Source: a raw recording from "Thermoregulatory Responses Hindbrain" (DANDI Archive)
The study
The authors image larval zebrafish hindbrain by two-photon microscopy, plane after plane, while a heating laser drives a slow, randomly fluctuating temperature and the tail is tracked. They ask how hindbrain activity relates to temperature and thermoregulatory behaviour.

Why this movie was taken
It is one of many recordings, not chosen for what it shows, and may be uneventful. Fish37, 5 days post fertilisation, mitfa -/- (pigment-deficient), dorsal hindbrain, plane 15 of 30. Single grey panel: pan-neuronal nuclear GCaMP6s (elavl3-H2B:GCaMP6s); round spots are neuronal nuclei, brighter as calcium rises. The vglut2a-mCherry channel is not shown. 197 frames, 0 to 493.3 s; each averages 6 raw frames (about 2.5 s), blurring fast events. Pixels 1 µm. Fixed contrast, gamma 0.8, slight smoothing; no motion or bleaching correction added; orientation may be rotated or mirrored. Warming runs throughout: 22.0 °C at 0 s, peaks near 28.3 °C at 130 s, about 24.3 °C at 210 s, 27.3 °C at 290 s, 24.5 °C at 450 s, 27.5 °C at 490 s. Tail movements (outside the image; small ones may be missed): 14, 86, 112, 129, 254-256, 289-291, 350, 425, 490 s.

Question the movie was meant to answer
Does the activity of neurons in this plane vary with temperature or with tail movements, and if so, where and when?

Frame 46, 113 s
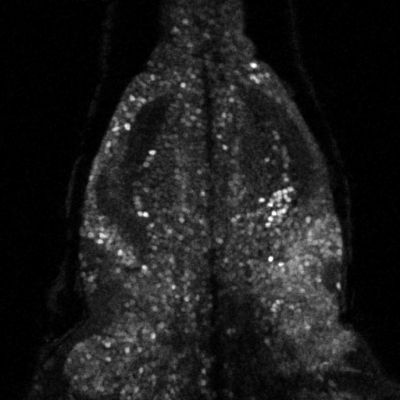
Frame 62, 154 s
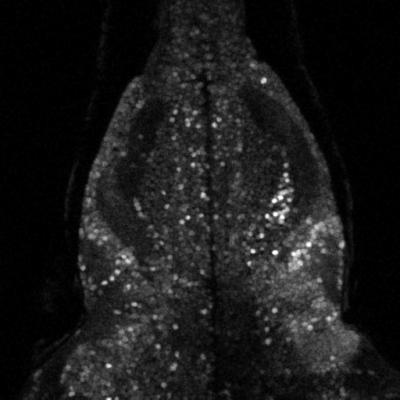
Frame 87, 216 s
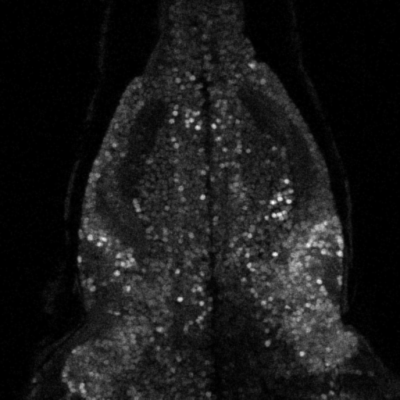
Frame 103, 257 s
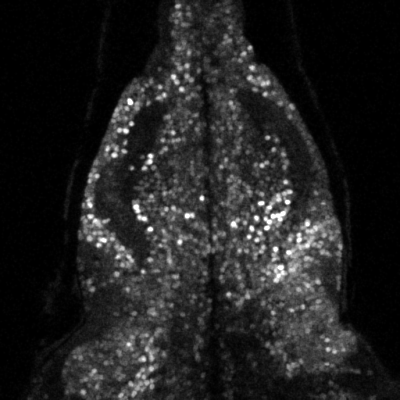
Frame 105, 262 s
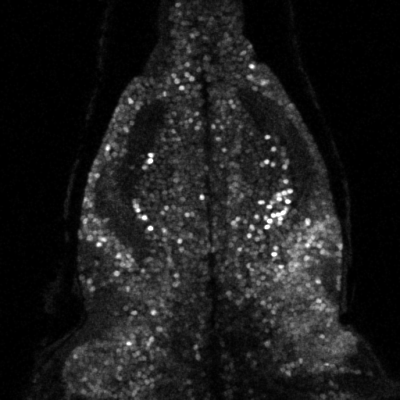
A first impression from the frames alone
One neuron appears to be switched on by some swims and to stay bright for about 100 s. Not singled out in the notes. The nucleus is absent in sampled frames from 0 to 111 s. A bright, slightly displaced candidate appears at 113 s, just after the 112 s swim, and it is distinct at 126 s. It stays bright in place at 141, 154, 169, 181, 196, 211, 216 and 224 s. It is weak or gone at 239 and 252 s, bright again around the 254-256 s swim (257-267 s), and visible at 279-393 s before fading by 408-423 s. It is not clearly restored after the 425 s swim. Nuclear GCaMP6s usually clears within several seconds, so about 100 s would need continued firing. Inference: this could be a cell whose persistent activity is set by particular movements. It stays on through both cooling and warming, so temperature tracking is unlikely. Focal drift is the main rival.

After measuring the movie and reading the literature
One hindbrain neuron stays active for two minutes
In one young zebrafish, one hindbrain nerve cell twice switched from nearly silent to very bright around the time of a tail flick and stayed bright for about two minutes or more, while most cells that responded to the same flicks faded within seconds; what keeps it on is not known.

What could not be tested comes first: neighbouring planes, tail direction and vigour, and eye position were unavailable. The cause of what follows is therefore open.

Most neurons responding in this plane brighten for a few seconds when the fish flicks its tail. One behaves differently. A nucleus about 70 µm from the midline was almost dark until a swim at 112 s, near maximum by 118 s, above half-maximum until 234 s and at baseline at 247-252 s. Around the 254-256 s swim it rose again and stayed above half-maximum until 408 s. A strict filter for silent start, step, more than 100 s of activity and return found this nucleus alone among 72 bright-varying nuclei here and none of 327 in five other fish. Shorter episodes of 60-100 s occur in eight other nuclei here and in all five other movies, so the cell may be the end of a range. Two other nuclei tie with it for longest autocorrelation.

The first reader's 113 s spot is a neighbouring nucleus, and a third, slower rise at 448-471 s had no detected swim.

Focus was the main worry. The nuclei around the cell match across transitions (r 0.88-0.95) while it changes several-fold; correlation with residual drift is weak (0.26, -0.28). Indicator decay is far too short: 81 responders to the 112 s swim halve in a median of 2.5 s, against 113 s, though an artefactual dip at 277 s shortens this measure in the second episode. Frame averaging and clipping cannot create the duration. Sustained activity is the natural inference; spikes were not recorded.

What sets it is unknown. Both steep rises follow swims, but so do both steepest rises of 54 of 135 nuclei, and swims at 14, 86 and 425 s did not set it. The first reader's reason for dismissing temperature fails, because slowly filtered temperature correlates at 0.68-0.74. That does not establish temperature either: corrected for 824 cells p is 0.15, held-out prediction of level fails, and filtered temperature and swim history correlate at 0.85.

The source paper, found as PMC10310322, describes neurons combining temperature and swims with a 10 s history; passages read do not report a minute-long state. Hindbrain persistence is known in heading and turning circuits. What remains is one cell's unusual duration, worth checking in the archive's adjacent planes.

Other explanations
1. Latch set by particular swims (first reader), about 25%, including accumulation over swims. For: both steep rises follow swims (rotation chance 1.9%); a 120 s leaky sum of swims gives r=0.65, beaten by no rotation of the swim train. Against: swims at 14, 86 and 425 s do not set it (-0.09, -0.06, -0.22), 490 s is too close to the end; setting swims do not stand out in population pattern or left/right counts; the third rise has no detected swim; and 54 of 135 bright-varying nuclei have both steepest rises after swims, so the alignment is ordinary here. Only 2 setting events.
2. Turning-state (ARTR) or eye-position neuron, about 13%. Against: ARTR switching is 0.1-0.6 per s; eyes not available.
3. Heading-direction neuron, about 5%. For: persistence between swims. Against: known cells are in rhombomere 1; this one is about 70 µm lateral, apparently mid-hindbrain (inference); no comparably strong opposite partner.
4. Focus or z drift, about 7%. Against: neighbourhood r 0.88-0.95; scan stabilisation, <4 µm axial resolution. For: weak correlation with drift, adjacent planes unseen.
5. Calcium overload or damage, about 5%. Against: two full returns to baseline.

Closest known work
Nearest opened: PMC10310322, the source of this dataset: neurons jointly driven by temperature and swim starts; it cites earlier work on activity consistent with integrating temperature fluctuations (not found in my search). Left as new: only the duration of one cell's episodes, not any demonstrated cause.
PMC10166860 (opened in part): rhombomere 1 heading network, activity stable between swims and moved by directional swims. Same: swim-shifted persistence. Differs: GABAergic ring population, region.
PMC10171858 (opened in part): ARTR persistence modulated by water temperature. Differs: left/right switching at 0.1-0.6 per s, bilateral population.
PMC4841782 (opened in part): ARTR, directionally tuned, slower fluorescence than vSPNs. Differs: no minute-long single-cell state in passages read.
PMC8260785 (not opened, abstract only): saccade-related activity with tonic cells during fixations.
PMC6936144 (not opened, abstract only): oculomotor integrator, persistent position coding.

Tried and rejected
Focus drift as main cause: disfavoured. Slow indicator decay: rejected. The 113 s spot as the same cell: rejected. Temperature as a demonstrated cause: I first favoured it on uncorrected tests; correction, calibration and held-out prediction did not support it. Instantaneous temperature: r=0.42. Swim alignment as special: not supported, 54 of 135. Left/right swim type: no separation. The loose screen found 34 runs of 80 s or more here and 81 in the other five movies; the traces plotted were mostly flickering or already-active cells, so a strict filter replaced it.

Processing: averaging 6 raw frames (2.5 s) and 0.6 px smoothing blur onsets but cannot create 100 s episodes; clipping (34% of disc pixels at 118-148 s) flattens the top only; no excerpting, the whole recording is shown. The one unresolved route is scan plane choice.

